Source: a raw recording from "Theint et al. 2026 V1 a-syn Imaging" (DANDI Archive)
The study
Thy1-jRGECO1a mice were injected in primary visual cortex (V1) with alpha-synuclein pre-formed fibrils, which seed aggregates, or a control solution, then imaged awake through a cranial window over the following months. It asks how cortical alpha-synuclein pathology affects spontaneous and visually evoked activity.

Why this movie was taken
One of many recordings in the collection, not chosen for its content, so it may be uneventful. Mouse 649, awake and head-fixed, upper layers of V1 (depth not given), 4 months after injection; which injection is not stated. By protocol, gratings drifting in one of 8 directions were shown to the opposite eye for 1 s, with 3 s of gray screen between; onset times and directions are unknown. Left: jRGECO1a fluorescence, which brightens when neurons and their processes fire and does not report aggregates. Right: same field, dF/F against each pixel's 30th percentile, 0% (black) to +60% (white); faint flickering grain is photon noise. 150 frames, 0 to 59.6 s, 0.4 s apart, each averaging 4 raw frames, excerpted from a longer recording. 1.1 µm per pixel; each panel about 410 µm wide. Rigidly aligned; motion in depth and bleaching uncorrected; may be rotated or mirrored.

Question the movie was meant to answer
Which neurons or processes in this field, if any, change fluorescence during grating presentation, when and where?

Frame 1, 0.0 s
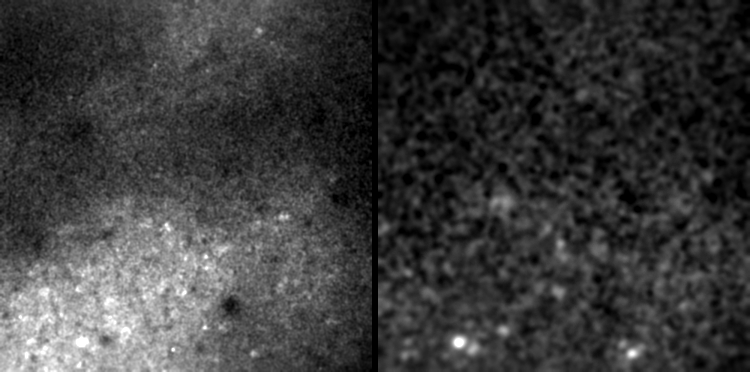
Layer 2/3 pyramidal neurons of V1, with the dendrites and axons woven around them, receive visual drive through the thalamus and from neighbouring cortical cells. When a neuron fires, calcium enters through voltage-gated channels and binds jRGECO1a, which brightens within a fraction of a second. In Thy1-jRGECO1a mice the V1 somatic signal then halves in only about 0.11-0.18 s (PMC6181368), so at 0.4 s sampling a short burst can be almost gone one frame later. In healthy mouse V1, many of these cells prefer particular grating directions, so any one grating should recruit only a subset. The experiment asks whether seeded alpha-synuclein pathology alters that firing, though this animal's injection is unstated and the sensor cannot show aggregates.

At this moment a few somata stand out above a mildly raised neuropil, several percent brighter than its usual level. One compact, soma-sized source, probably a cell body, is near the top of the +60% scale within the brightly labelled tissue, and a second, smaller one is active about 190 µm away; a few weaker spots may be other cells or dendrites. The dimmer tissue shows little beyond photon noise, perhaps because overlying vessels or uneven depth and expression reduce its signal, so silence there is less certain. The small round dark gap is probably a vessel in cross-section. Without stimulus times, this activity could be evoked or spontaneous.

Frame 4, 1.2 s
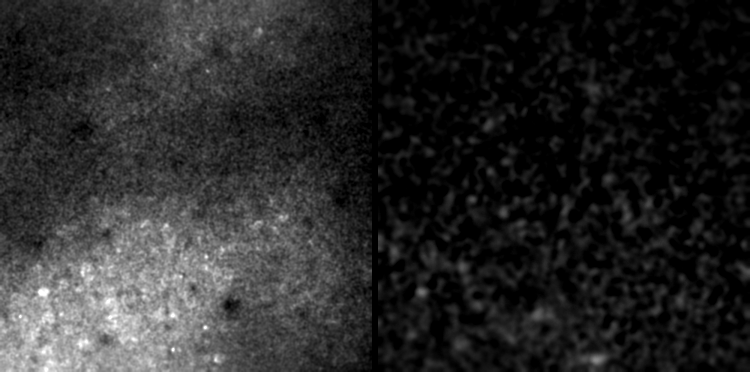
Activity passes between a few sparse neurons rather than recruiting the population together. The strong source from the first note, probably a pyramidal cell body, stays high at 0.4 s, is falling by 0.8 s and is near baseline by 1.2 s, while the smaller distant one fades sooner. A second soma-sized source about 70 µm from the first is moderately raised at 0.4 s, reaches +60% by 0.8 s and has mostly decayed by 1.2 s. It probably fired a brief burst, with the fall reflecting calcium clearance and sensor unbinding. The order does not show that one cell drove the other. A weaker source near the original distant one appears at 1.2 s.

The surrounding tissue brightens slightly at 0.4 s and dims broadly by 1.2 s. The tiny steady puncta in the labelled tissue keep their contrast as it dims, which a shift of focal depth should not allow, so a change in shared neuropil activity is the likelier reading. No coordinated grating response is evident.

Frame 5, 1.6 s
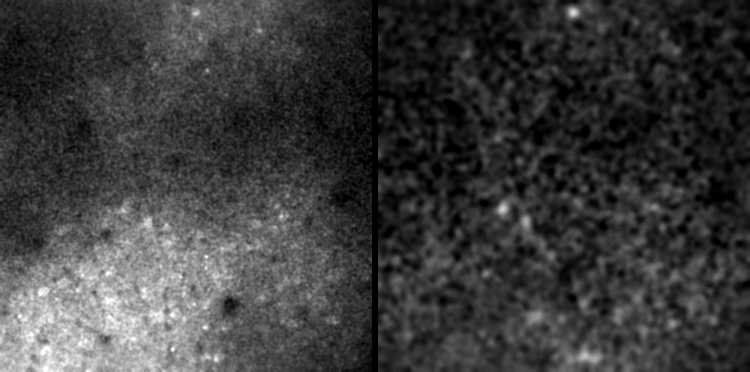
A different sparse set of neurons or processes becomes active, while the population as a whole still shows no strong response. One compact source, in the opposite labelled patch that had been quiet, rises from near baseline within 0.4 s. About 230 µm away, at the edge of the brightly labelled tissue, two more appear together roughly 30 µm apart. These two could be neighbouring cell bodies with shared input, or a soma and a process of one cell. The abrupt onset fits brief spiking and calcium entry. A fourth source, close to the weak one of 1.2 s, also strengthens.

The surrounding tissue also brightens broadly, reversing the dimming at 1.2 s. Rising synaptic and axonal calcium in the neuropil probably causes this, perhaps grating-driven: dense and dim regions rise together and the fine structure of the tissue is unchanged, which argues against a depth shift. In other mouse V1 recordings, neuropil fluctuations are likewise coherent over at least 200 µm (PMC5519560).

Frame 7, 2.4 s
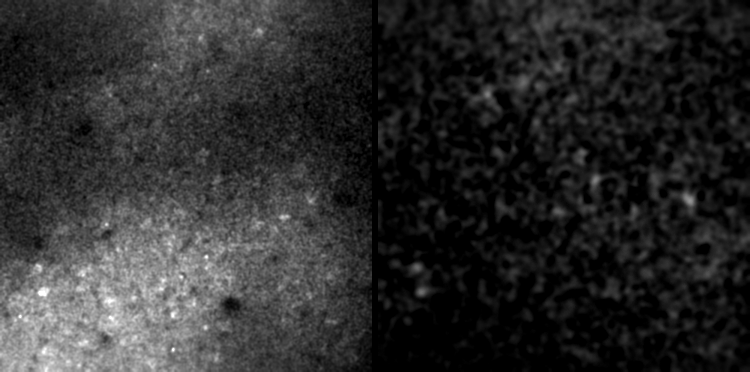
The neurons that brightened at 1.6 s do not stay active: by 2.0 s their signals are back near baseline and the surrounding tissue has dimmed with them. A fall that complete within 0.4 s is what this line allows, since 0.4 s spans two to four of its reported half-decay times (PMC6181368). Brief firing followed by calcium clearance therefore explains the event without any change of focus.

At 2.4 s a new, weaker set appears: one compact source, and about 310 µm away a pair roughly 30 µm apart in the brightly labelled tissue, matching small bright bodies that are probably somata. Modest firing could cause this. The densely labelled neuropil dims further while the opposite, dimmer region rises slightly, so the two regions do not always move together. The vessel-like gap and the tiny puncta keep their contrast, which gives no sign of a changed focal plane. Nothing here resembles a sustained population response to a 1 s grating.

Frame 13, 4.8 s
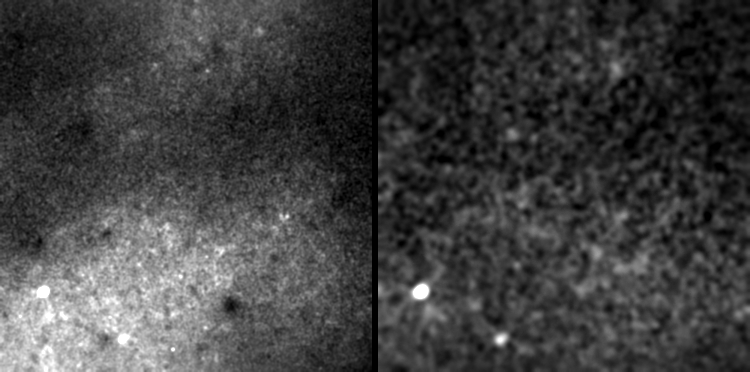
Two neurons in the brightly labelled tissue become strongly active, about 100 µm apart, while most of the population stays quiet. The stronger fills a soma-sized disc and exceeds +60% at 4.8 s after showing almost no signal at 4.4 s; it occupies the site of one of the weak pair at 2.4 s and of the second cell to fire at 0.8 s. So abrupt and large a rise probably reflects a burst of spikes loading the cell body with calcium. The neuropil also rises, but a comparable rise at 3.2 s came with only a weak signal in this cell, so the cell's response is its own.

Between these times, several other probable somata brighten modestly at 3.2 s. Two remain raised at 3.6 s, when others join, including one in the opposite labelled patch. Nearly all fade by 4.0 s as the neuropil dims, which fits short bursts and fast clearance. Without stimulus times, the paired activation could be grating-evoked or spontaneous.

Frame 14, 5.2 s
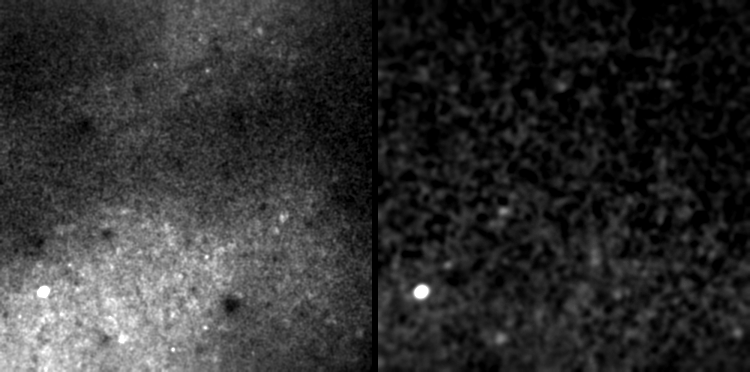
The more strongly active neuron keeps its calcium high while its partner and the surrounding tissue fall. Its soma-sized disc still exceeds +60% at 5.2 s. The display is clipped there, so whether calcium is still rising or beginning to clear is hidden. Because jRGECO1a clears quickly in this line, a signal this bright after 0.4 s suggests continued spiking or a very large burst. The second neuron, about 100 µm away, drops to about half its earlier rise, which suggests a smaller or earlier-ending burst; the two cells share an onset but not a time course.

The neuropil dims across the whole field, including the sparsely labelled region, where much of it returns to or below baseline. Synaptic and axonal activity is probably subsiding, since the tiny puncta stay as bright as before and a focus shift should have weakened them. The first neuron's persistence through this dimming shows that its firing is independent of the shared signal. No wider population joins in, and its link to a grating remains unknown.

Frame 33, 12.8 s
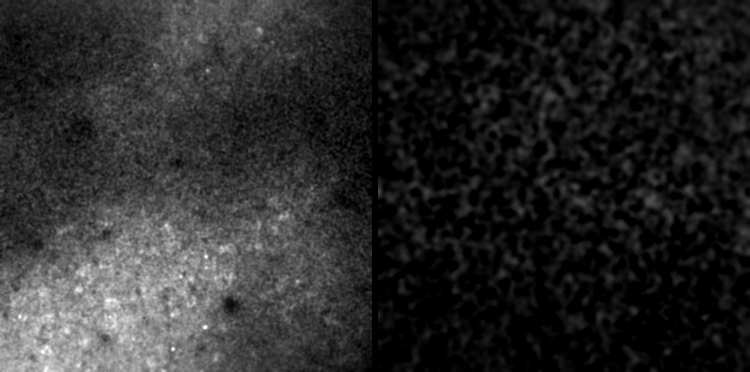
One neuron dominates this interval by firing repeatedly. The cell that exceeded +60% at 5.2 s falls to about +23% by 6.0 s, climbs back to nearly +60% at 6.8 s, is quiet at 7.6 and 8.0 s, and peaks again near +60% at 9.2 s before fading by 9.6 s. Each peak probably reflects a new burst of spikes, with jRGECO1a clearing between them.

Meanwhile, other sources take turns. At 6.4 s one brightens about 100 µm away, at a different site from the earlier partner, with a faint extension that may be a dendrite; at 6.8 s a close neighbour and a more distant soma join the repeating cell. The earlier partner itself fires at 8.4 s while its surroundings are low, and at 8.8 s another cell rises beside the vessel-like gap. Solitary somata signal at 10.0 and 12.4 s, and three appear 60-70 µm apart at 10.4 s while the neuropil is low, which favours local firing over any field-wide change. All have faded by 12.8 s.

The neuropil is raised at 4.8 and 8.8 s, tempting given the 4-s grating cycle, but also at 6.4 and 11.2 s and not at 12.8 s. It shows no repeatable grating response yet.

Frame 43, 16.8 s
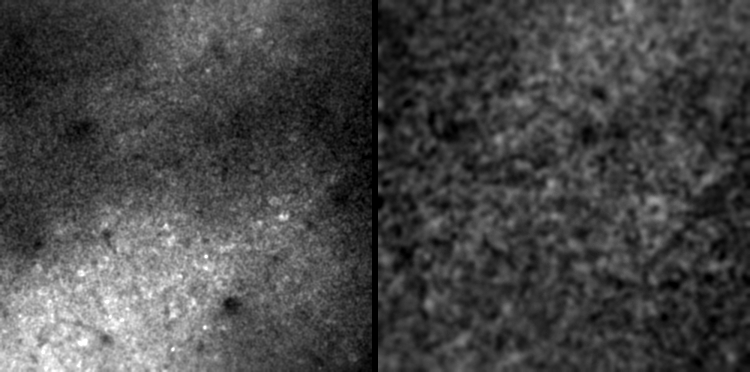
One neuron gives the clearest sign of local firing in this interval. At the margin of the brightly labelled tissue, a compact, soma-sized source rises strongly by 14.0 s and stays high through 14.8 s, even as the neuropil around it falls to or below baseline, then is gone by 15.6 s. It outlasts the roughly 0.15 s half-decay of this sensor, so it probably kept spiking for about a second. About 275 µm away, another source is briefly raised at 13.6 and 14.0 s, so its origin is less certain.

By 16.8 s nearly the whole field brightens from its low at 16.0 s, by about a fifth and most visibly in the dimmer tissue. One cell near the 13.6 s source appears as a faint ring, as expected if the sensor fills cytoplasm around a darker nucleus. Synchronous neuropil input, evoked or arousal-related, probably produces this rise, because the tiny puncta and the fine structure of the tissue are the same in both frames. The rise falls 8 s after the one at 8.8 s, but none occurred at 12.8 s, so neuropil locking to gratings is unproven.

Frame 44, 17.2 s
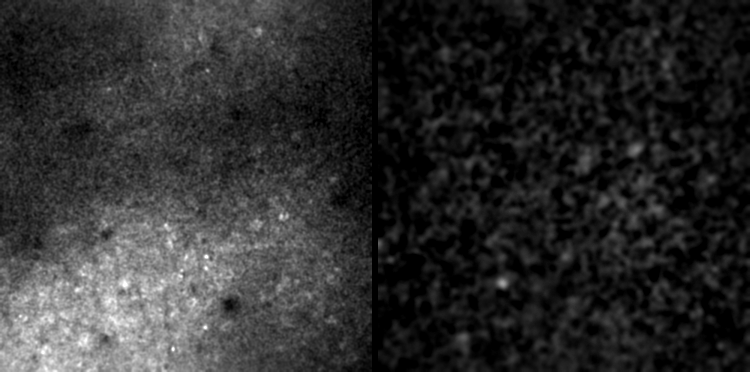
The field-wide rise at 16.8 s does not last. By 17.2 s the neuropil is back near baseline almost everywhere, most obviously in the dimmer tissue, and the ring-shaped cell has lost its outline. Such a drop in 0.4 s is compatible with a brief surge of synaptic and axonal calcium, because jRGECO1a in this line halves in under 0.2 s and the strong somatic signals in this movie also lose about half their height in one frame. The tiny puncta keep their brightness through the fall, which argues against a depth shift. What triggered the surge, a grating, arousal or cortical rhythm, is not shown.

Against this fall, one compact source in the densely labelled tissue stands out, matching a small bright body that is probably a soma. A weaker, elongated source about 205 µm away, in the dimmer tissue, could be a cell body or a dendrite. Both stand out while their surroundings dim, which favours sparse local firing. No population grating response is evident.

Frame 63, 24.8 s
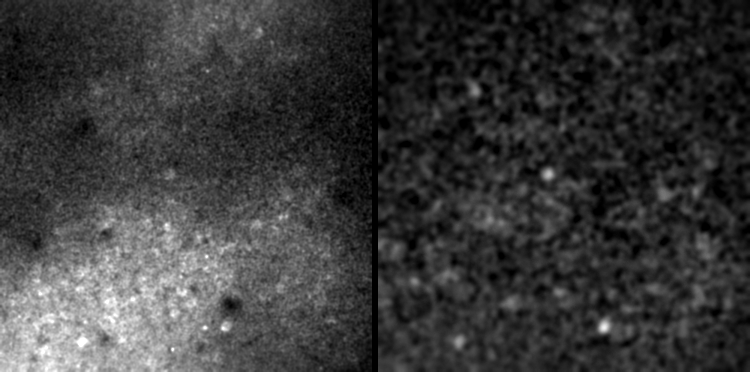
The local network keeps firing sparsely while the neuropil swings quickly up and down. The neuropil is low at 18.8, 19.6, 22.4 and 22.8 s but raised at 19.2, 20.0 and 22.0 s. Separate somata take turns: one at 17.6-18.0 s, a neighbour about 30 µm away at 18.4 s with a faint extension that may be a dendrite, two more at 19.2 s, one at 20.0 s, and a weaker one at 20.4-20.8 s. A soma about 110 µm from the vessel-like gap holds its signal through much of 21.2-22.0 s. Small rises at its site recur 1.2-2.4 s into each of the last five 4-s cycles, as a grating-driven cell would do.

At 23.6 s the neuropil brightens with two somata about 45 µm apart in the dense tissue and two in the opposite patch. It falls again by 24.4 s and recovers at 24.8 s. The cell beside the vessel-like gap fires at 24.0 s, stays raised at 24.4 s while the neuropil is low, and remains the brightest source at 24.8 s, so its firing is sustained and its own. Another stands out about 180 µm away in the dimmer tissue. The neuropil rises follow no regular 4-s pattern.

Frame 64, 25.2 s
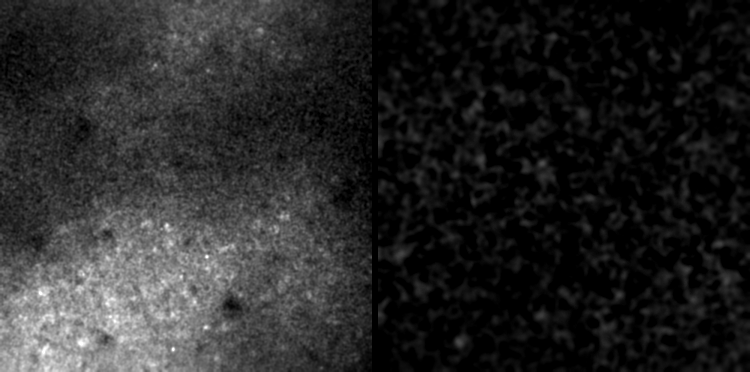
The neurons and neuropil lose nearly all of their raised signal within 0.4 s. The cell beside the vessel-like gap, the brightest source at 24.8 s, is indistinguishable from its surroundings by 25.2 s, and the one about 180 µm away in the dimmer tissue leaves at most a faint trace. If both stopped spiking early in this interval, calcium clearance and fast unbinding of jRGECO1a would leave only a small tail. Much of the neuropil falls to or below baseline with them, while the tiny puncta stay as bright as before and the vessel-like gap keeps its contrast to within noise. The fall therefore reads better as the end of a shared bout of activity than as a change of focus, though nothing here shows what ended it.

One soma in the dense tissue that was active at 23.6 and 24.8 s keeps a weak residue, which could be slower calcium clearance or a few further spikes. No grating response across the population emerges.

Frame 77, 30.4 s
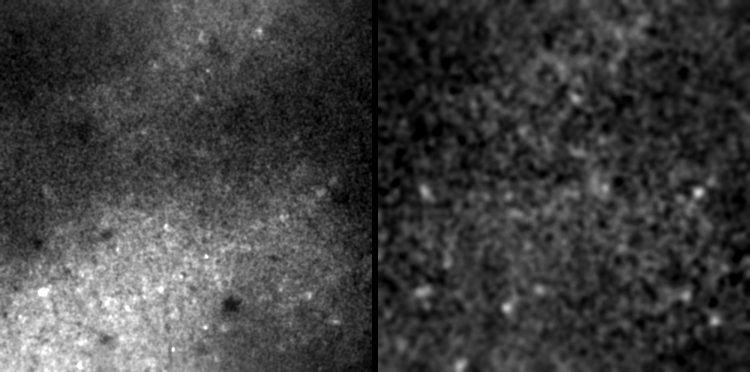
Strong solitary activations in a few neurons give way to a broader but weakly patterned rise. One soma in the densely labelled tissue, at the site of the weak residue at 25.2 s, bursts twice: it reaches about +47% at 27.2 s, halves by 27.6 s and reaches +60% at 28.0 s, then decays to about +27% at 28.4 s and is gone by 28.8 s even as the neuropil rises. That stepwise fall is what calcium clearance would produce. Before it, the marginal cell of 14.0 s signals weakly at 26.0-26.4 s, and the soma about 110 µm from the vessel-like gap rises slightly again near 26 and 29.6 s, keeping its 4-s rhythm.

At 29.6 s the surrounding tissue is low, yet a different soma about 40 µm from the bursting cell is strongly raised, and a weaker, crescent-shaped cell signals about 40 µm from the vessel-like gap. That contrast favours spike bursts loading individual cells with calcium.

By 30.4 s both have faded, the whole field brightens and roughly eight scattered sources appear, spanning about 300 µm. Shared visual or arousal-related input could recruit them; the steady puncta give no sign of a depth shift. Neuropil rises at 28.8 and 30.4 s, with a dip between, do not match a 4-s grating cycle.

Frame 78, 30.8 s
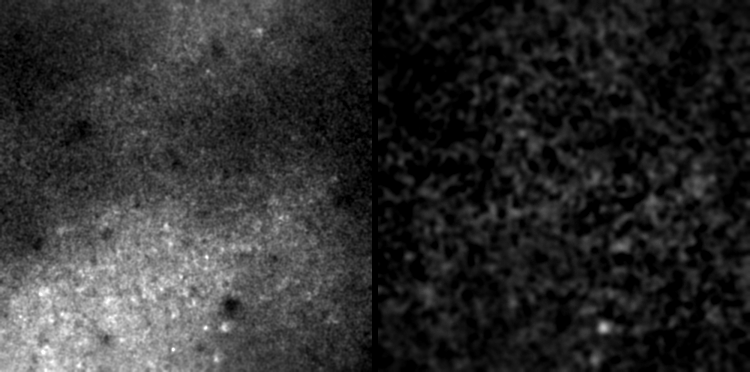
The broad rise at 30.4 s collapses within 0.4 s, leaving one neuron clearly active. The neuropil falls back near or below baseline across most of the field, and the roughly eight scattered sources lose nearly all their signal together. Brief, shared input followed by fast calcium clearance could do this, since jRGECO1a in this line halves in under 0.2 s. The puncta and the vessel-like gap change no more than their frame-to-frame noise, so a depth shift is not needed. Noise also limits what can be said about the weakest of the eight.

Against that fall, a compact, soma-sized source beside the vessel-like gap, the cell that was active at 24.0-24.8 s, rises from near baseline, with a much weaker one about 40 µm away. A short spike burst probably loads the brighter cell with calcium. Its rise while the neuropil falls makes it independent of the shared event. No grating response across the population is evident.

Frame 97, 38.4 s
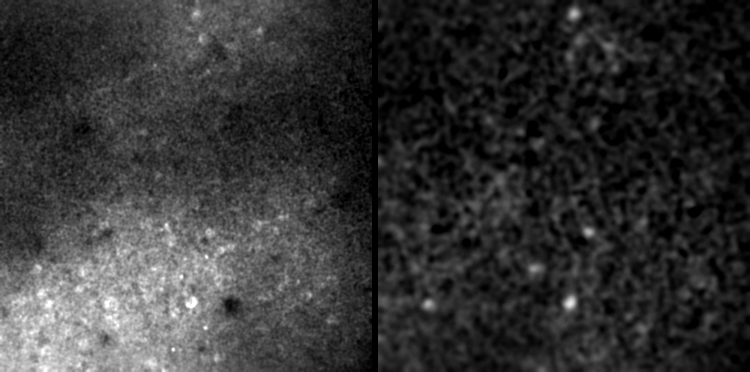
Several neurons fire together more than once in this interval. At 31.2 s the cell beside the vessel-like gap and the repeatedly bursting cell about 205 µm from the gap both reach about +60%, with a close neighbour of the latter at about +40%, while the neuropil is near baseline. Both strong cells are active again at 32.8 s. At 36.4 s about six somata rise with the neuropil, the strongest about 80 µm from the gap, which stays near +60% at 36.8 s and is gone by 37.2 s. Shared visual or arousal-related input could recruit such groups.

Around 37.6-38.0 s three cells that favour the same part of the 4-s cycle signal: the one about 110 µm from the gap, one near the field's edge, and the marginal cell of 14.0 s. By 38.4 s the strongest signal comes from a soma-sized ring about 40 µm from the gap, as expected for sensor in cytoplasm around a darker nucleus. Three weaker sources lie 50-160 µm away and a fifth about 320 µm away in the opposite patch; two of the three were also active at 36.4 s.

The neuropil dips deeply at 34.4-34.8 s, when every strong cell is silent. The puncta stay bright, so this is probably a real lull rather than lost focus.

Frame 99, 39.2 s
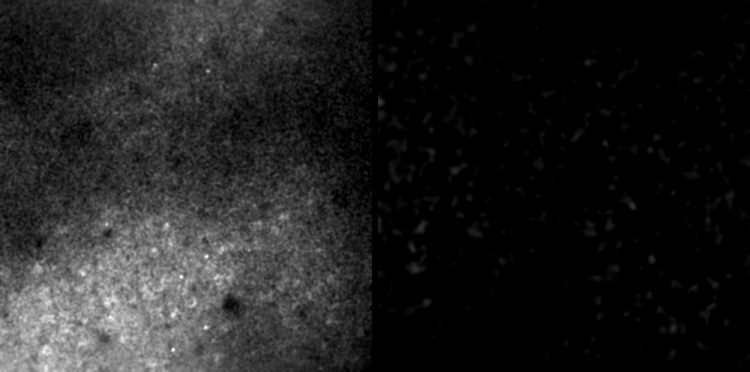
The neurons that became active together at 38.4 s follow separate time courses before the whole field goes dark. By 38.8 s the strongest, ring-shaped cell has dropped to about half, while a soma about 80 µm away brightens to become the strongest and a third, about 155 µm from the ring cell, holds nearly steady. The weakest of the nearby group and the source in the opposite patch have faded. This mix of rising, holding and falling while the neuropil dims favours individual spike bursts over one shared cause.

By 39.2 s every source is lost and nearly all the tissue falls below baseline, about 8% under its usual level, including regions where no cell had been active. For jRGECO1a in this line, 0.4 s of clearance removes most of a somatic signal, so the cells need only have stopped firing. The tiny puncta keep their full brightness, which makes a depth shift an unlikely cause of the darkening. A brief, shared silence of the neuropil is the better reading, and similar dips occurred before, as at 34.8 s. Nothing in the frames ties this one to the end of a grating.

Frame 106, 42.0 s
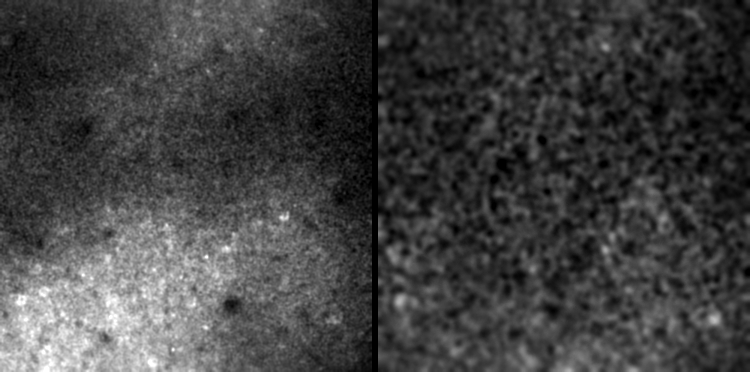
One neuron in the densely labelled tissue fires what is probably a strong spike burst while the population stays near baseline. The neuropil is back at its usual level by 39.6 s, so the silence at 39.2 s lasted well under a second. About 205 µm from the vessel-like gap, the repeatedly bursting soma rises to about +31% at 40.0-40.4 s, exceeds +60% at 40.8 s, keeps about +35% at 41.2 s and has faded by 41.6 s. This build-up and graded decline fit calcium loading, then clearance. The residue stands out while the surrounding neuropil dims, so its signal is local. A second soma, about 80 µm from the gap, is also briefly raised at 40.0 s.

At 41.6 s a cell is modestly raised about 40 µm from the gap, probably the ring-shaped neuron of 38.4 s reactivating.

By 42.0 s the neuropil brightens across the field, and two somata, at least one ring-shaped, appear about 345 µm apart, one only some 25 µm from the neuron that burst. Shared input probably drives this; the soma about 110 µm from the gap that follows the 4-s cycle rises with them. The neuropil as a whole shows no such rhythm.

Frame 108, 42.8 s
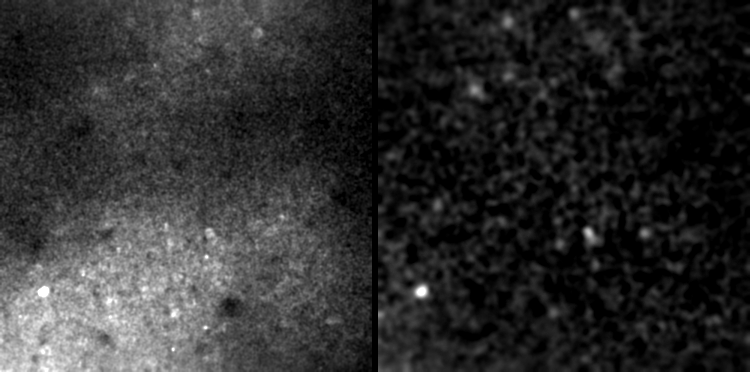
The neuron that burst around 40.8 s probably fires again by 42.8 s, about 2 s after its earlier peak. Its soma, about 205 µm from the vessel-like gap, shows no clear signal at 42.4 s, then nearly reaches +60% as the neuropil dims across most of the field. A local rise this large against that fall favours a spike burst loading the cell with calcium.

At 42.4 s about ten scattered sources stand out in both labelled patches, more than in almost any other frame so far, and most are lost by 42.8 s. Input shared across the field, followed by fast clearance of calcium from the sensor, would explain both steps. Two of the sources outlast the rest. A soma about 80 µm from the gap, also active at 36.4, 38.8 and 40.0 s, holds its signal and gains a short extension, perhaps a dendrite or adjacent cell, while one in the opposite patch leaves a weak residue, as calcium clearance would. Both cells of 42.0 s have faded. A grating could have supplied the shared input, but the staggered timing shows no clear population response to one.

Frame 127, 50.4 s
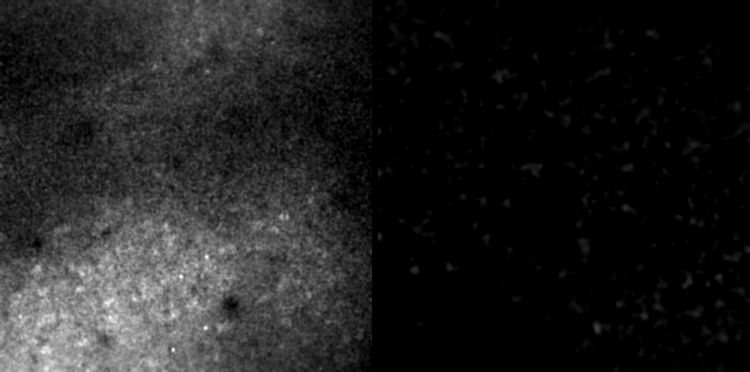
The neurons activate sparsely and repeatedly, then the whole field darkens. The cell that burst at 42.8 s shows little at 44.0 s and is moderately raised again at 45.2 s. A different neighbour about 25 µm away, at the site of the marginal cell of 14.0 s rather than the ring-shaped cell of 42.0 s, stays weakly raised from 43.2 to 44.4 s, is near baseline at 45.2 s and bursts to about +55% at 46.0 s, with a fine process extending from it, before fading by 47.2 s. Such alternation fits independent firing of two neighbours. The burst comes 32 s, or eight grating cycles, after its 14.0 s event.

At 46.4 s about six sources rise with the neuropil, and at 46.8 s one in the opposite patch and two in the dense tissue are strongest, as shared input might cause. The brightest of 46.4 s, about 60 µm from the vessel-like gap, is lost at 47.6-48.4 s and fires again at 48.8 s. By 49.2 s it has been joined, about 70 µm away, by the soma that follows the 4-s cycle.

At 50.0 and 50.4 s nearly everything falls about 8% below its usual level, as at 39.2 s. The tiny puncta stay bright, so a brief lull of the neuropil is likelier than a depth shift.

